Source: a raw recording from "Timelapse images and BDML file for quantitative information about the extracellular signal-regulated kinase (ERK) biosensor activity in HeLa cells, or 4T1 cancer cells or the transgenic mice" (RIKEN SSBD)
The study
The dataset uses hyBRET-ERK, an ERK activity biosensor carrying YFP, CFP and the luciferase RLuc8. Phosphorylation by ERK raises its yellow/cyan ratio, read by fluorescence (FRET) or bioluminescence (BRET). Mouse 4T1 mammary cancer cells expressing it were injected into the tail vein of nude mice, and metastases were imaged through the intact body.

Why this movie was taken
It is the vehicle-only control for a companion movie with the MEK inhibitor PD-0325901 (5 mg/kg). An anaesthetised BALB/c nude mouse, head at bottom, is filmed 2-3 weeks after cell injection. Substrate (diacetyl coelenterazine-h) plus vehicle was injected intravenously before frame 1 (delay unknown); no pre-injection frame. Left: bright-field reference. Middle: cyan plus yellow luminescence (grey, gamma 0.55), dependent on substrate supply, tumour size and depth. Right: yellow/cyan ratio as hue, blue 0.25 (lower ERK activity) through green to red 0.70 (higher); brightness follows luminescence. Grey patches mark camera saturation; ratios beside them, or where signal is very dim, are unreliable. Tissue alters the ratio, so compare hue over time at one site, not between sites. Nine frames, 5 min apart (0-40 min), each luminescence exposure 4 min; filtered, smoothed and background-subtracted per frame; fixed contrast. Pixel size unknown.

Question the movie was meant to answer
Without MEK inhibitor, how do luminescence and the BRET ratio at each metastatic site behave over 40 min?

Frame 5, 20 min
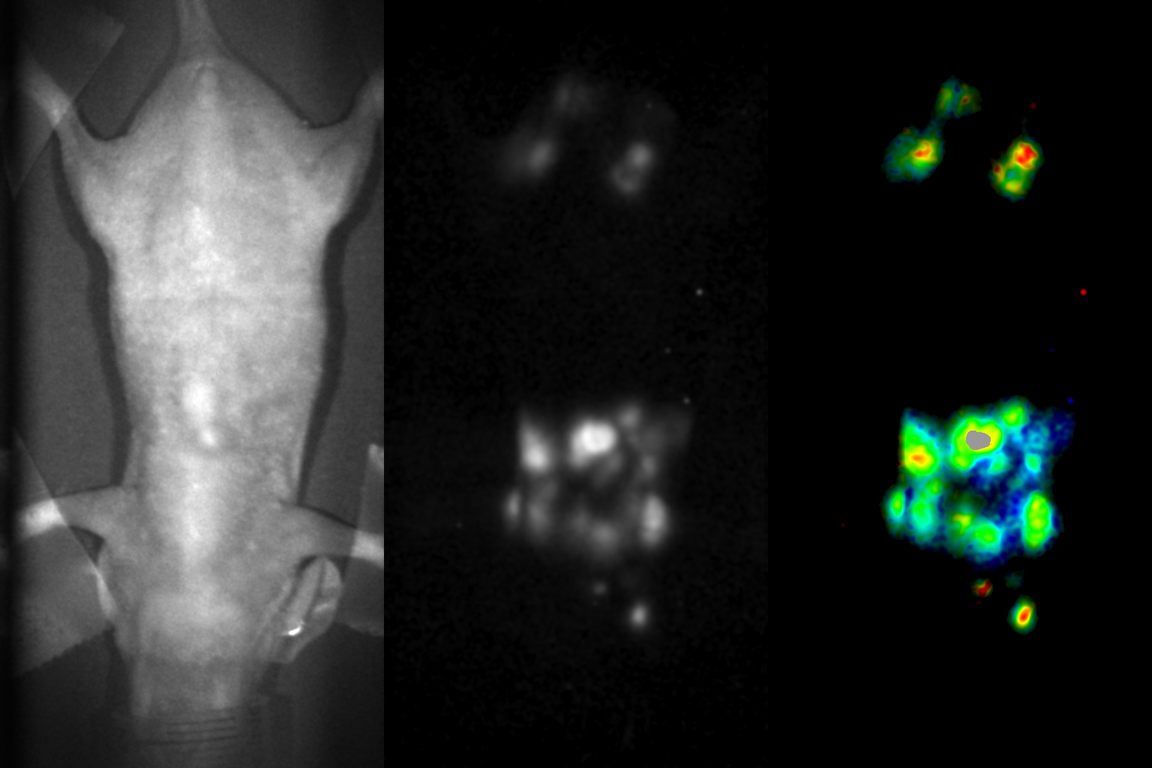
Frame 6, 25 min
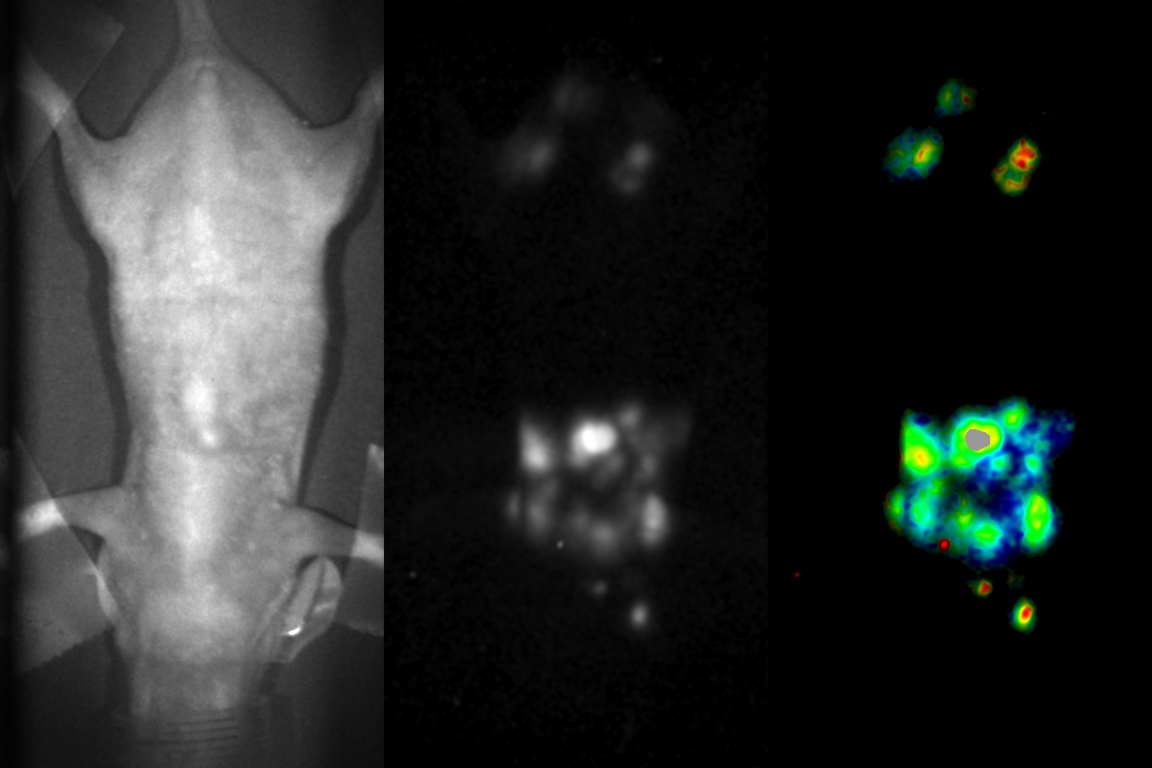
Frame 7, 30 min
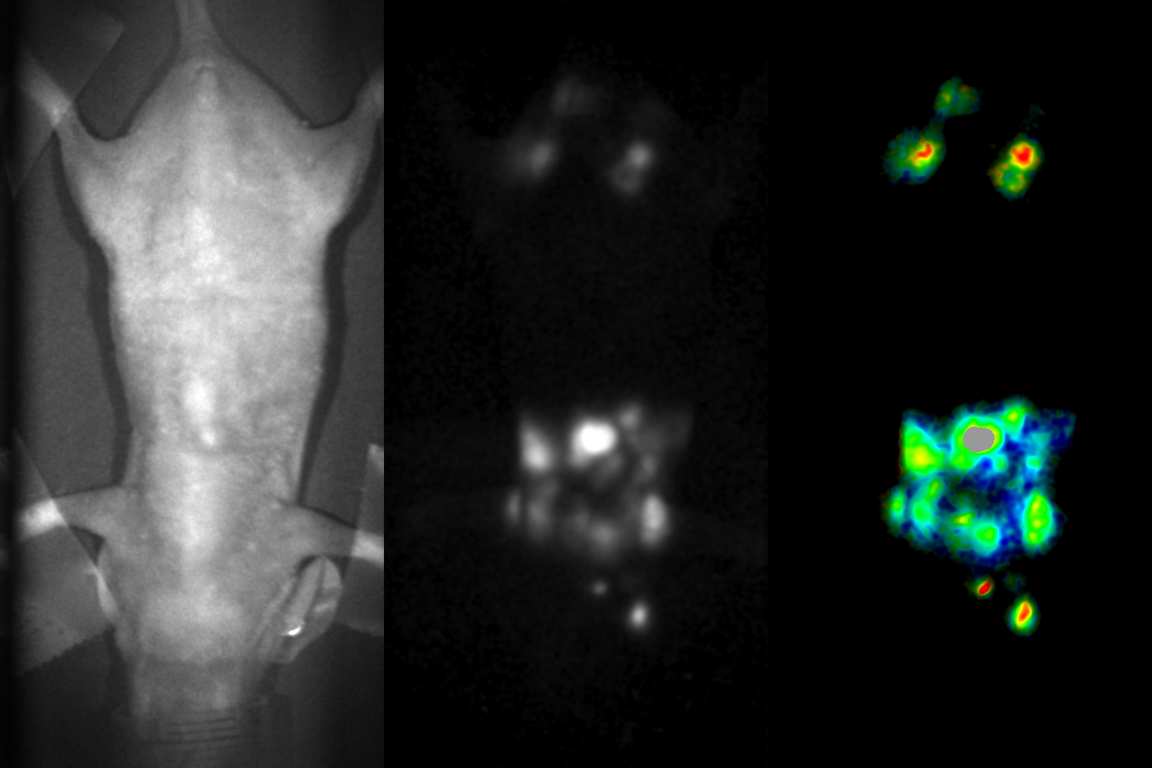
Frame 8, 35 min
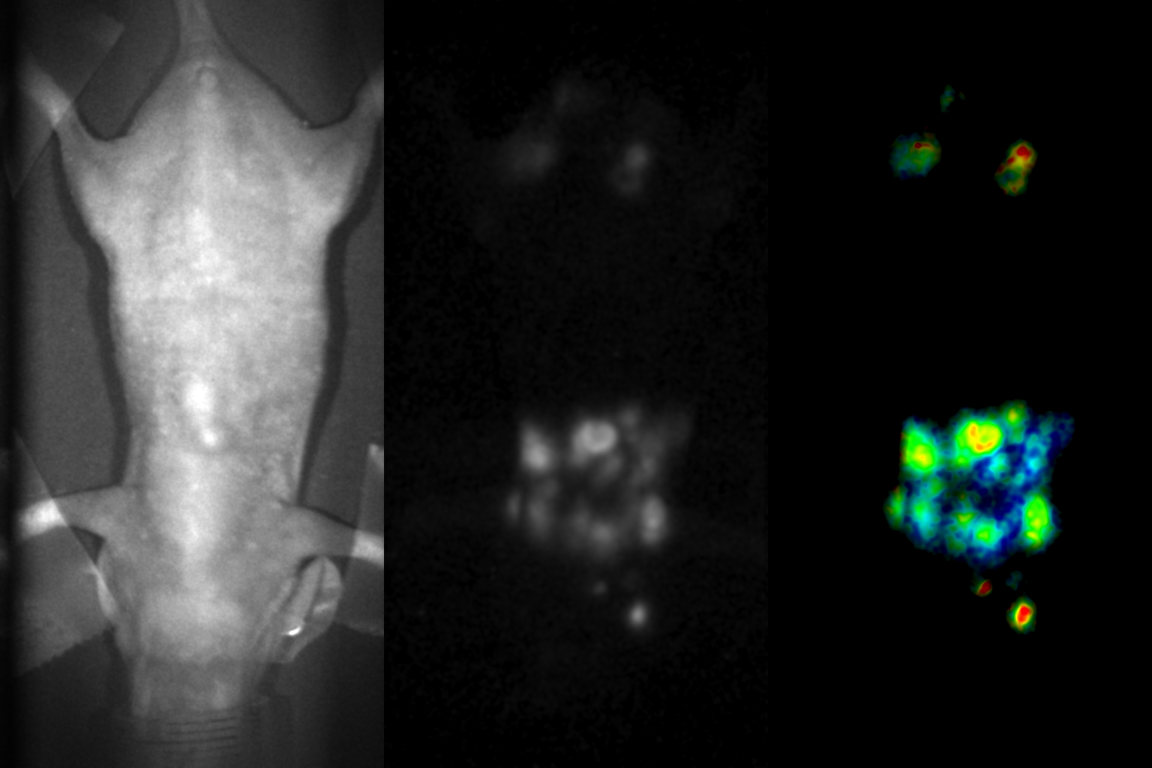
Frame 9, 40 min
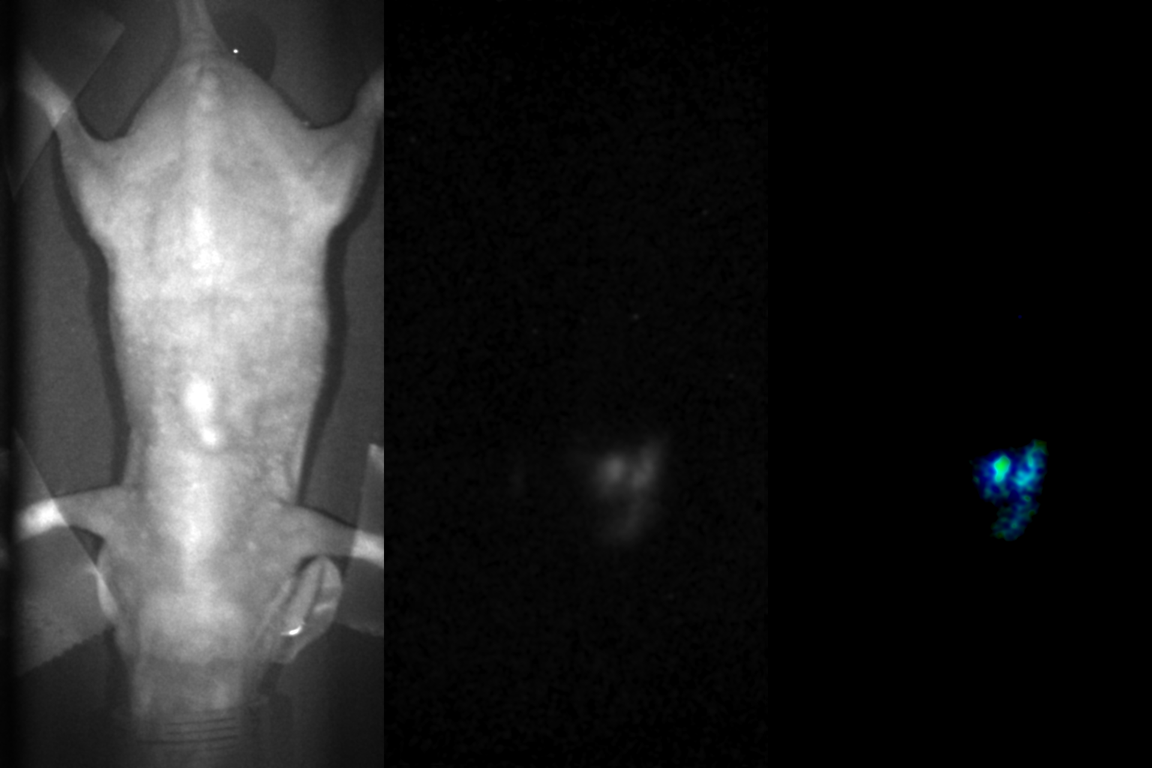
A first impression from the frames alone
The half-light frame at 35 min may be a time average across an abrupt shut-off. Seen: after the 30 min brightening, chest and neck sites fall by roughly half and pelvic sites by somewhat more at 35 min, then nearly all go dark. Each frame integrates 4 min of a 5 min interval. Inference: a colony that glowed normally and then stopped partway through the 35 min exposure would look half as bright with an unchanged ratio, which matches the central colony's preserved ratio. The apparent gradual decline could therefore be a switch lasting a minute or so. The larger pelvic loss would mean the pelvis failed earlier or was already fading. A true gradual decline remains possible.

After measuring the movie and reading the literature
Control mouse's tumours went dark, probably at death
In one untreated control mouse, 16 of 17 measured tumour spots lost between a fifth and 70% of their light at 35 minutes and were almost dark at 40, just as fluid appeared by the tail; the animal may well have died, but the 4-minute exposures cannot show whether the light stopped abruptly or faded over a few minutes.

First, what could not be tested. Whether light stopped abruptly needs sub-exposures or a shorter-exposure repeat; neither exists. The available test fails to discriminate: an instant switch, a 1-min fall and a 4-min fall each fit 16 of 16 sites that went dark. The first reader's 'switch lasting a minute or so' is possible, not shown.

The underlying event is real in this one mouse. Of 17 automatically detected tumour sites, 16 had less than 5% of their 30-min light at 40 min, and 12 less than 1%. At 35 min those 16 retained 29-82%: pelvis 29-35%, chest 38-82%, neck 37 and 53%. The single inhibitor-treated mouse showed no terminal loss.

Time averaging is built into the data: each frame integrates 4 min, so the half-light value is necessarily an average, and a smooth fall and a switch give the same number. Per-frame background subtraction may clip the faintest residual light. What survives is that the fall was quick: ordinary substrate decay, with a half-life of about 9 min, cannot take most colonies to darkness by the next exposure, and the 8 sites fitted required a time constant of 1.4 min or less.

The reader's own checks gave mixed results. One shared lost fraction is not seen, although sites scatter similarly between earlier frames. Among four peaks still lit at 40 min, two kept 87-88% at 35 min and then brightened, as predicted; two kept only 66-74%, overlapping colonies that went dark. The ratio stayed within 0.03 at only 7 of 15 usable sites, and the central colony is saturated at 30 min.

The bright-field panel adds something the reader missed: a dark, glinting patch beside the tail base appears only in the last frame, with body and forelimb paling. Paling is weak evidence, since the inhibitor mouse brightened comparably early on. I infer urine and circulatory collapse or death, at about 0.75. Oxygen loss as the cause, and trapped lung air sustaining the spared patch, are untested here.

The nearest paper opened, PMC3723249, already shows that tourniquet, hypoxia and death abolish tumour luciferase light in nude mice, and that injected air restores it. What remains is an unplanned RLuc8 example with many metastases and a spared patch. The passages read of the source paper do not mention the collapse. Practical consequence: the last two control frames should not be used as a physiological baseline.

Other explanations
1. Gradual decline over about 4-6 min (0.55). Fits 16 of 16 dark sites with a 4-min ramp; the longest ramp was 4.0-6.5 min at 8 hand-chosen sites. Not excluded.

2. Ordinary exponential substrate decay (below 0.05). Published half-life is about 9 min. At the 8 sites fitted, a single exponential needs tau of 1.4 min or less. The rise at 30 min and the 2 undimmed residual peaks also oppose it.

3. Camera or shutter failure (below 0.03). It would dim all sites equally; 2 of 4 residual peaks brightened from frame 8 to 9.

4. Processing: per-frame background subtraction could clip the faintest light and exaggerate 40-min darkness, but it cannot explain colonies at tens of percent of full scale vanishing. Below 0.05 as the main cause.

5. Loss of substrate delivery without anoxia (0.1-0.15). Not tested here. In the firefly tourniquet experiment light fell within 2 min although substrate had been present.

6. Urination under anaesthesia, unrelated to the light loss (0.15). Coincidence in one animal cannot be excluded.

7. One simultaneous switch at all sites (0.15). The 35-min fractions spread 0.29-0.82, but earlier frame pairs scatter about as much (log-SD 0.13-0.39, against 0.30).

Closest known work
Nearest: PMC3723249 (opened). Same: in nude mice, luciferase tumour light falls within 2 min of a tourniquet, disappears in systemic hypoxia and after death, and returns when air is injected. Different: firefly luciferase, which also needs ATP; thigh xenografts; deliberate killing. Left as new: only an unplanned instance with RLuc8/diacetyl coelenterazine-h, many metastases in one view, and a patch that stays lit.

Others opened in passages: PMC3427339, drug-induced vascular shutdown lowers tumour light over hours. PMC12221400, review of NanoLuc light as a brain-oxygen readout. PMC4514857, carrier oxygen alters bacterial light. PMC3254645, anaesthetics alter firefly signal mainly by haemodynamics. PMC5997707, the source.

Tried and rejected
Against the abrupt-switch reading:
- Instant, 1-min and 4-min declines all fit 16 of 16 dark sites.
- No single shared fraction: 0.29-0.82; chest pixel map 0.37-0.92, 5th-95th percentile. With frames 5-6 as reference one neck site shows no loss (1.00), so frame 7 is a doubtful baseline.
- 2 of 4 still-lit peaks did lose light at 35 min.
- Only 7 of 15 sites kept the ratio within 0.03; left pelvis fell by 0.157.

Against the death reading: body paling of similar size occurred early in the MEKi movie.

Dropped from my first draft: 'spared territory lost at most about 14%' (3 hand-picked points); the 0.54 shared fraction at the spared edge (mixing with neighbours); per-colony stop times (not identifiable).

Drift, shutter failure and display scaling were considered and do not explain it. The last search was refused by the limit.

